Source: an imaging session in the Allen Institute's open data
# One picture in eight lifts the inhibitory network of a running mouse's visual cortex

Inhibitory neurons in the upper layers of visual cortex are often described as reporters of the animal's state: they tune broadly to stimuli and they follow running and arousal. In this mouse, over tens of seconds, their activity did swell and subside together like a change of state. Yet a large share of those swells came from the screen. While one particular photograph was being flashed, three-quarters of the inhibitory cells were more active, and they stayed so through the blank intervals between its flashes. As long as the mouse ran without licking, the identity of the picture predicted the network's level several times better than running speed did.

The session also contains an unplanned experiment. About halfway through, the mouse gave up its task but went on running in front of the same pictures. The network's rhythm carried on almost as before. What did turn the network down, for a second or two each time, was stopping to drink.

## The circuit and the experiment

Cortical inhibition comes from several families of cells. Parvalbumin (PV) cells inhibit the cell bodies of excitatory neurons, and somatostatin (SST) cells inhibit their dendrites. VIP cells mainly inhibit SST cells, which inhibit them in return. Layer 1 holds further types, including neurogliaform cells. Other work shows that these types differ systematically in how they follow brain state (Bugeon et al., 2022, Nature).

Here all the families carried the calcium indicator jGCaMP8s, so they were seen together but cannot be told apart by label. The recording covers 642 inhibitory cell bodies in a 400 µm wide column of primary visual cortex, in a four-month-old male mouse. Eight planes, from 38 to 305 µm deep, were each imaged about 9.5 times a second for an hour. Activity is given as percent fluorescence above a cell's baseline, and differences as percentage points.

The mouse was still in training on a change-detection task with eight natural photographs. One picture flashed for 250 ms, followed by 500 ms of grey, over and over, until another replaced it. Licking after a change earned water. In the first 26 minutes the mouse reported 87 of 109 changes and licked at 2 of 16 sham changes. It then tailed off, and in the last 26 minutes it reported none of 145. It ran for 95% of the hour, averaging 32 cm/s while working and 48 cm/s after quitting.

## Inhibition comes in two alternating waves

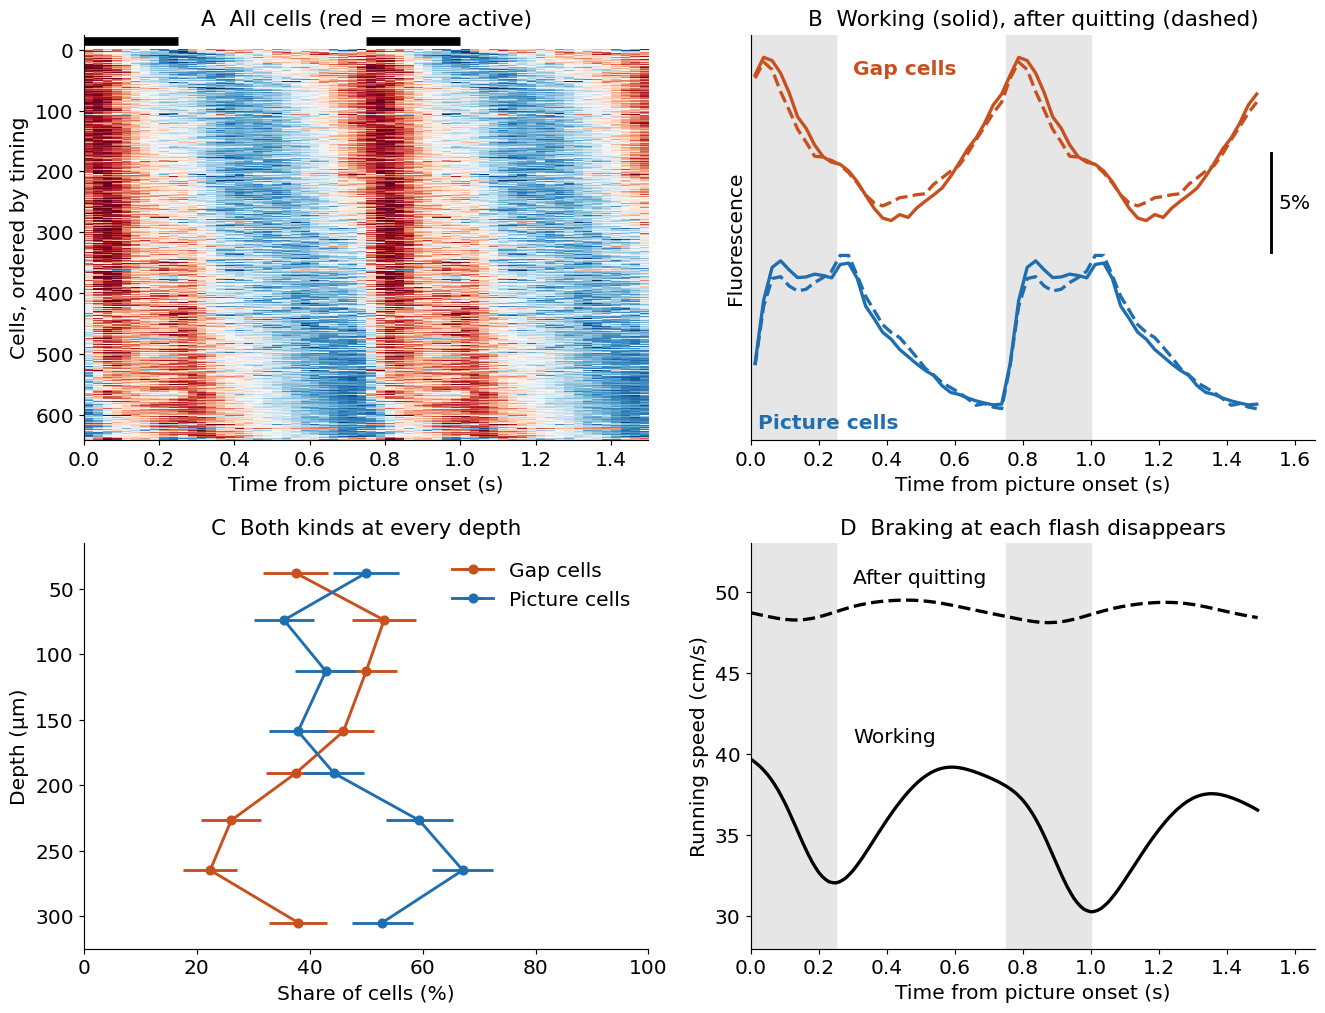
The cells divided the flash cycle between them (panels A and B; bars and shading mark the pictures). In 310 cells, 48% of the total, activity rose with the picture and sank during the grey. I call these picture cells. About half of them peaked just after the picture appeared. The other half kept climbing and peaked 200 ms later, as it vanished. The surrounding mesh of axons and dendrites, the neuropil, also brightened with each picture, and about 70% of these cells kept a clear response when its signal was subtracted in full.

Another 252 cells, 39%, climbed during the grey. These gap cells reached their lowest point about 0.44 s into the cycle, rose until the next picture arrived, and then fell. Their timing was reproducible: of the cells that climbed in one set of minutes, 99% also did so in the remaining minutes. The climb belonged to the cell bodies, since the neuropil did not share it on average.

The two groups lie on a continuum, and both were present at every depth (panel C). Gap cells made up 50% of cells between 74 and 159 µm, but only 24% at 227 to 265 µm, where picture cells reached 63%. Their share recovered to 38% in the deepest plane.

Identified VIP cells are known to ramp up between familiar pictures in this task and to be suppressed when a picture appears (Garrett et al., 2020, eLife). Many gap cells are therefore probably VIP cells, though they also made up 38% of the cells in the top plane, in layer 1, where other types are common. Picture cells probably include PV and SST cells. My guess at the mechanism is mutual inhibition: each picture recruits one group, which holds down the other until the grey releases it. If so, it is no simple seesaw, because outside the flash rhythm the two groups rose and fell together (correlation 0.77).

## The waves outlast the mouse's interest

A ramp that peaks as the next picture arrives looks like preparation, and the working mouse did seem to treat flashes as moments of decision. It braked by an average of 7.6 cm/s at repeats, even when it did not go on to lick. After it quit, this braking shrank to 0.5 cm/s (panel D).

The gap cells kept ramping. Their rise in the later part of the grey was 4.3 points during work and 3.2 points afterwards, so three-quarters of it survived. Picture cells responded with 6.0 points during work and 6.1 afterwards. Most of the ramp therefore needs neither the rhythm of the legs nor the pursuit of water. The loss remained at matched running speeds. It could reflect attention, but it could equally reflect the passage of time.

The circuit also went on marking changes that the mouse ignored. After quitting, picture cells answered a new picture with 13.0 points, double their usual response, and were back to 6.6 by its second flash. Gap cells, which showed no net rise to a repeated picture, rose by 3.9 points to a new one. Adaptation of picture-specific inputs after a single flash would produce this pattern. Whatever changed when the mouse gave up, these cells still received news of the change.

## One picture raises the level of the whole network

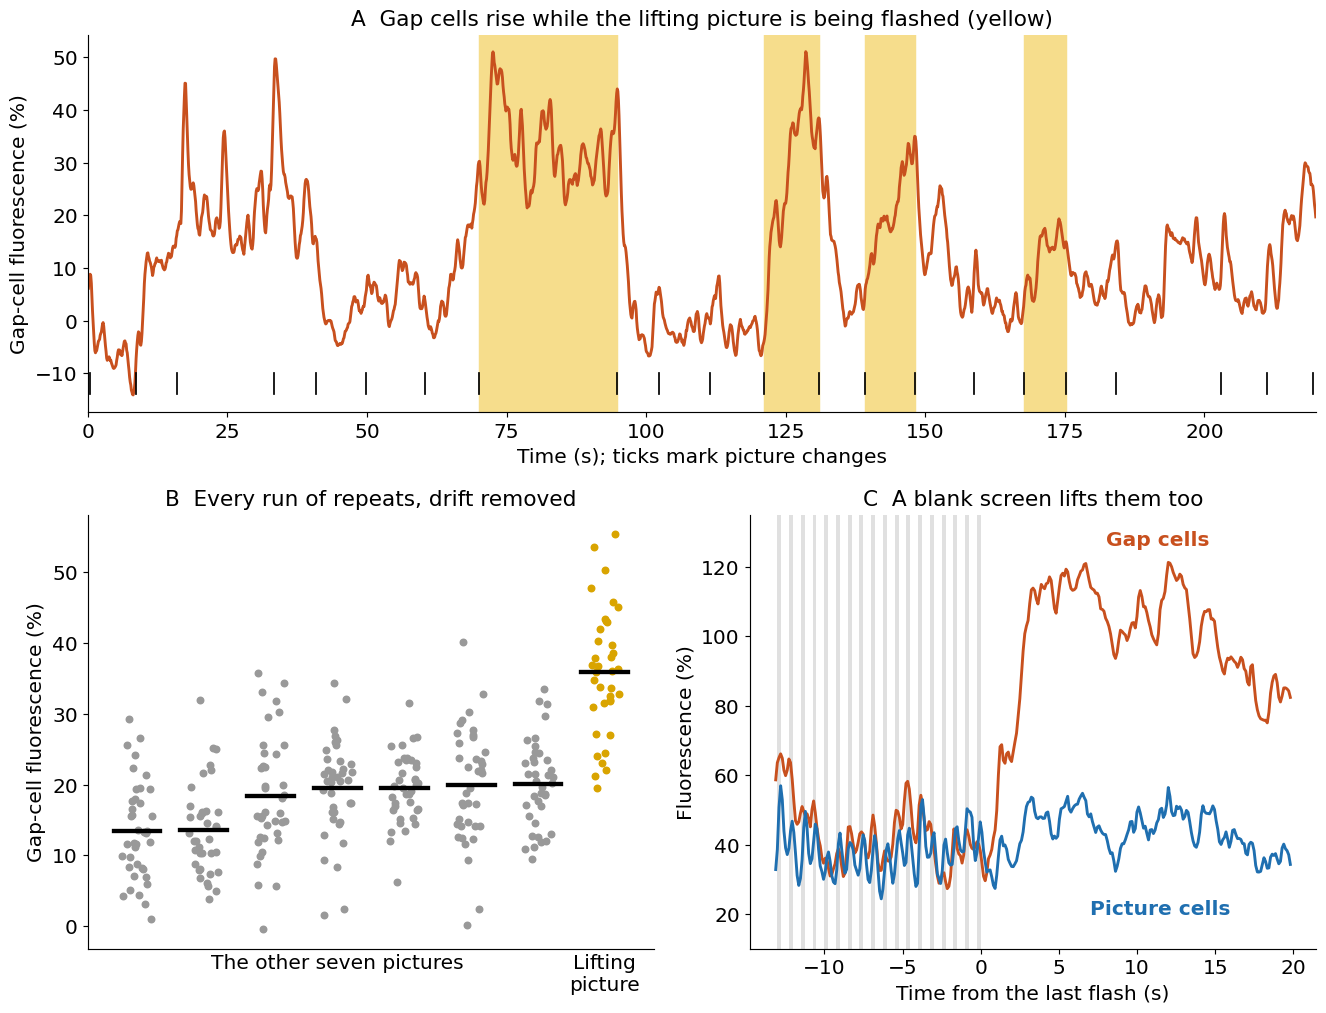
Beneath the flash rhythm lay much larger, slower shifts (panel A). During repeats of one photograph, which I call the lifting picture, gap cells averaged 36% above baseline. During the other seven they averaged 14 to 20%. All 37 measurable runs of the lifting picture lay above the median of the other runs (panel B), and none of 5,000 shuffles of the picture labels produced so large a difference.

The lift was widespread. Activity was significantly higher in 479 cells and lower in 60. This was the most effective of the eight pictures for 59% of all cells and for 76% of gap cells. Even picture cells sat about 7 points higher. The lift appeared both while the mouse worked (15 points in gap cells) and after it quit (21 points).

It was not a large response to each flash. The lifting picture evoked a step of only 3.9 points in picture cells, near the bottom of the range of 3.1 to 9.4. Instead, it raised the floor. Gap cells were 19 points higher at the very end of the grey and 17 points higher during the picture. Their fluorescence built up and faded with a time constant near 1.8 s, but this is weak evidence for a cortical memory. Their estimated firing, which nearly doubled, switched within the first flash cycle, so the slowness may lie in the calcium signal.

The main rival explanation is arousal, because the mouse ran about 7 cm/s faster during this picture. Allowing for speed, however, reduced the lift only from 19 to 18 points. Away from licking, and with slow drift set aside, picture identity predicted 37% of the variation in mean network activity in held-out data. Running speed predicted 4%, or 7% with its last few seconds included. That advantage belongs to uninterrupted running: over the working period, stops and all, picture and running each predicted about a sixth.

The lift also survived deliberately excessive subtraction of the neuropil signal. Pupil size was not available, so arousal that leaves little trace in running remains possible, and panel A shows that some large swells occurred under other pictures too.

## A blank screen does something similar

The ends of the session, when the screen was presumably blank, offer a clue to the mechanism. When the flashes finally stopped, gap cells rose within about three seconds, and averaged 101% above baseline against 45% just before (panel C). Of the gap cells, 93% took part. Running speed did not change, and no comparable step during the preceding hour was as large. At the start of the session the reverse occurred: gap cells fell from 32% to 12% when the flashes began. That case is weaker, because the mouse also slowed and began to drink, and gap cells had been almost as low in the first seconds of the recording, without any pictures.

These are two single events, and surprise could contribute to the final rise. Still, they suggest that the stream of pictures holds gap cells below the level they would otherwise reach in a running mouse. On that view, the ramp is the beginning of an escape that each new flash cuts short. The cells most raised by the blank screen tended to be those most raised by the lifting picture, with a correlation across cells of 0.54. One other picture reached 0.40, and the remaining six were negative.

VIP cells in this area are known to favour low-contrast stimuli and to be suppressed by high contrast (Millman et al., 2020, eLife). My guess is that the lifting picture presents a bland or faint region to this patch of cortex, and so fails to recruit the usual suppression. The photographs were not available to check this. One result goes against the simplest version: two other pictures drove picture cells about as weakly, yet left gap cells at only 14 and 20%. Weak drive alone is not enough, and the suppression may come from a particular subset of cells or from the surrounding cortex.

## Stopping to drink turns the network down

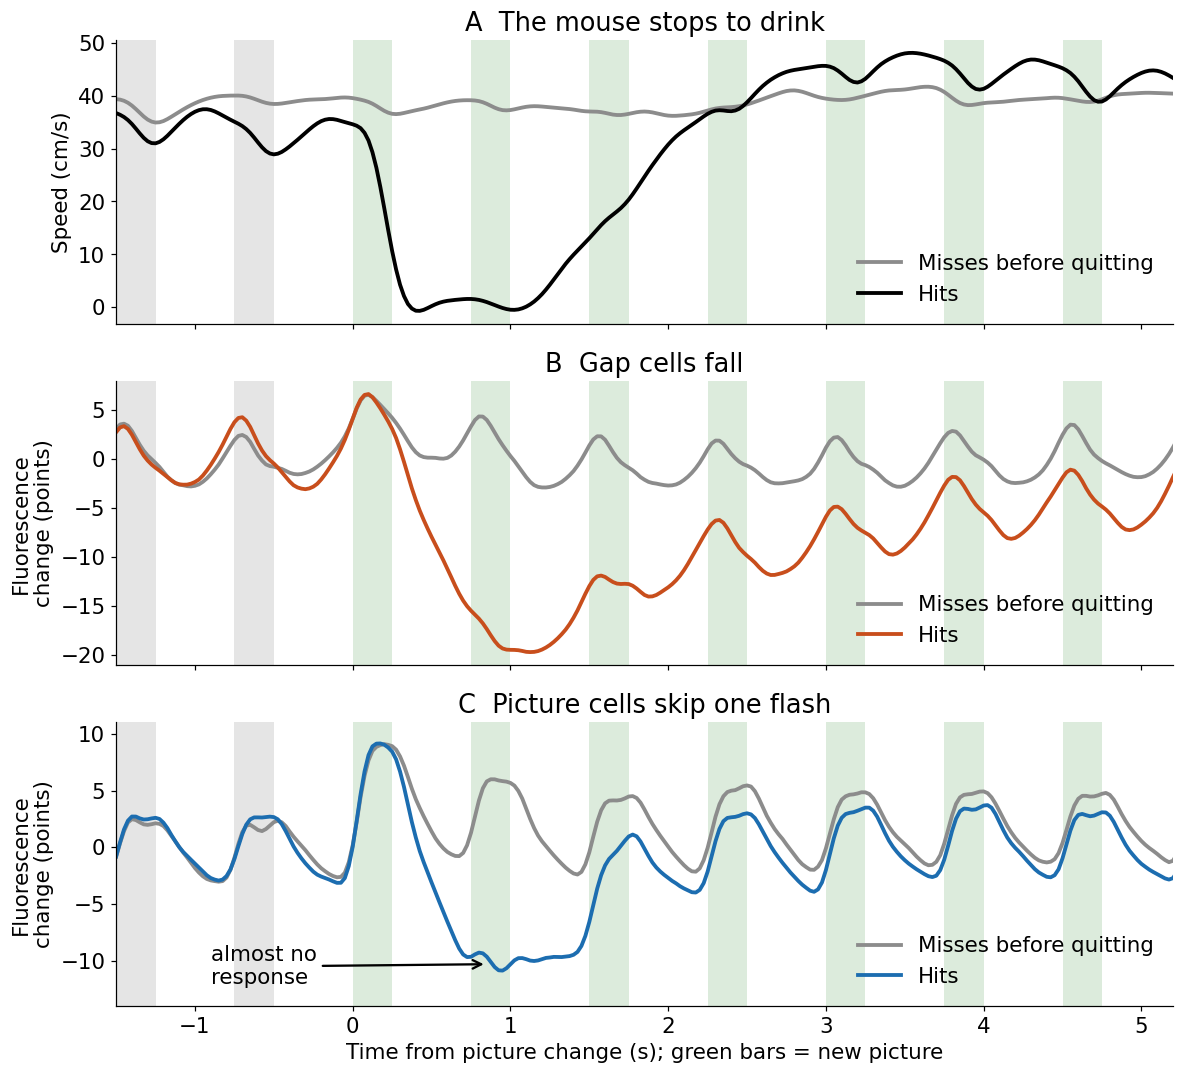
On each of its 98 hits the mouse halted, licked at about 0.43 s, and stood for roughly a second. During that pause 574 cells, 89%, lost activity, and only 15 gained; about 500 still fell with the neuropil subtracted in full. The network mean fell from 18% above baseline to 4%. Misses produced no such fall. The legs came first: speed was halfway down by about 0.2 s, gap cells by 0.6 s and picture cells by 0.7 s, delays that include the decay of the indicator.

The flash that arrived during drinking evoked almost nothing. On misses from the same part of the session, picture cells answered it with 7 points. On hits they stayed near the bottom of their dip, and then responded fully to the next flash as the mouse set off again.

The fall is unexpected, because reward activates most VIP cells across the cortex in mice learning an auditory task (Szadai et al., 2022, eLife). Here 97% of gap cells fell after a reward and only two cells among them rose. One possible reason is that this mouse's rewards always interrupted a run. Unrewarded stops with licking, lasting about 0.55 s, lowered the network by 4 points, with a similar pattern across cells (correlation 0.83). Brief stops without licking lowered it by 2 to 3 points, and rewarded stops, measured the same way, by about 11. Rewarded stops were deeper than speed alone predicted, but they were also the longest, so drinking and standing still cannot be cleanly separated.

Withdrawal of the excitation that accompanies locomotion may explain much of the fall. Movement of the brain is an unlikely cause, since the fall lagged the halt and included the neuropil, which a small shift of focus should hardly dim. The missing flash response has a duller possible cause that I cannot exclude: the mouse may narrow its eyes as it drinks.

## Once the mouse is running, speed matters little

Gap cells gained only 2 to 3 points between about 30 cm/s and speeds above 65 cm/s, which helps explain why picture identity could dominate in a mouse that hardly ever rested. They were 14 points lower at a standstill, as if their drive from locomotion saturated at a moderate pace. But more than 90% of the time at a standstill came in brief stops to lick, mostly for water, so this is largely the drinking dip again. The session does not show how these cells behave at quiet rest.

Within running, individual cells followed speed weakly. Activity increased with speed in 48% of cells and decreased in 8%, with a median correlation of only 0.06. The share that increased grew with depth, from 21% at 38 µm to 77% at 305 µm. Some of this gradient may be borrowed from the neuropil, which followed speed more closely at depth: with excessive neuropil subtraction, the shares became 17% and 41%. A plausible source is speed-related input arriving in the middle layers.

## The mouse overlooked the picture that drove picture cells hardest

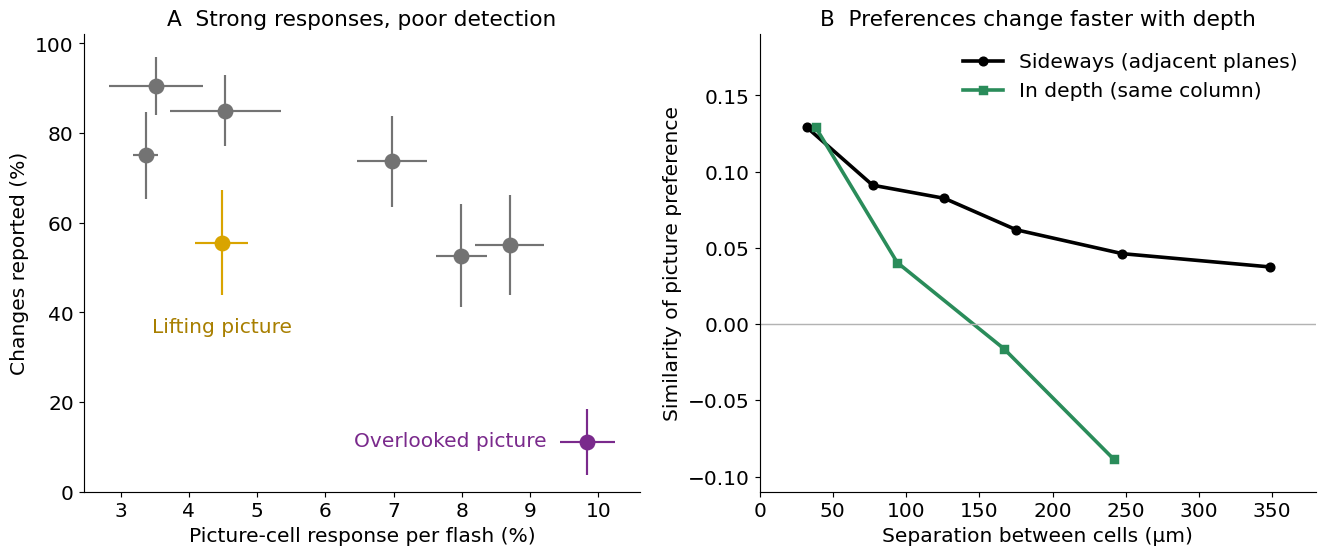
Up to its last reward, the mouse reported only 2 of 18 changes to one particular picture, against 96 of 137 changes to the others. This overlooked picture was far from invisible to the cortex. It evoked the largest flash response of all eight in picture cells, 9.8 points, while the best-detected picture evoked less than half as much (panel A). These responses were measured after the mouse had quit, so licking and braking cannot have produced the difference.

Across the eight pictures, stronger responses went with poorer detection (correlation −0.79). This is a lead and no more. It rests on eight points and weakens without the overlooked picture. With responses measured while the mouse was actually working, it was about −0.5 and within the range of chance, and it was only −0.31 for the earliest part of the response to a change. The neuropil showed the same pattern, and excessive subtraction of it left no significant trend in the cell bodies.

For a given picture, larger responses were, if anything, slightly more likely to precede a hit (correlation 0.18). Gap cells were more active before hits than before misses, but that difference disappeared once time in the session, picture and speed were taken into account. Inhibition therefore does not seem to veto detection from trial to trial. Strong inhibitory responses probably mirror strong local excitation. My guess is that this partly trained mouse was licking for certain visual features, and that the pictures that best drive this patch of cortex lack them.

## Picture preferences are layered more than they are columnar

Beyond the preference they shared, cells had stable preferences of their own, which correlated at 0.86 between separate halves of the data. These were only weakly shared with neighbours (panel B). Cells in adjacent planes and within 50 µm of each other sideways had a similarity of 0.13, which fell to 0.04 beyond 300 µm. Similarity fell faster with depth, reaching −0.09 for cells in the same column but 200 µm or more apart. Zero here means no more alike than an average pair. Both trends exceeded shuffles and survived heavier neuropil subtraction, and the depth trend held among gap cells alone and among picture cells alone.

Functional group mattered as well. Fluctuations unexplained by picture or speed were twice as correlated among gap cells (0.22) as among picture cells (0.10), although gap cells did not cluster within a plane. Gap cells behave like a dispersed group with a common input, and picture cells more like individuals. The latter fits evidence that neighbouring PV cells differ in tuning and are most strongly connected with excitatory cells that share their selectivity (Znamenskiy et al., 2024, Neuron). The depth trend probably reflects the different inputs and cell types of each layer.

## How far this goes

This is one hour in one patch of one mouse, with no excitatory cells recorded, so the effect of this inhibition on its targets is unknown. Cell identities are inferred from timing alone. Responses began almost exactly at the logged picture onset, which implies a constant clock offset of some tens of milliseconds; differences in timing between cells are more trustworthy than absolute delays. The four deepest planes also brightened by about 30% over the second half hour with almost no focus drift, for reasons that could be optical or biological. For that reason I draw no conclusion from the overall level of activity before and after quitting.

Within those limits, the session shows that a slow, network-wide shift in inhibition, of a kind easily attributed to the animal's internal state, can be set off by which picture is on the screen.

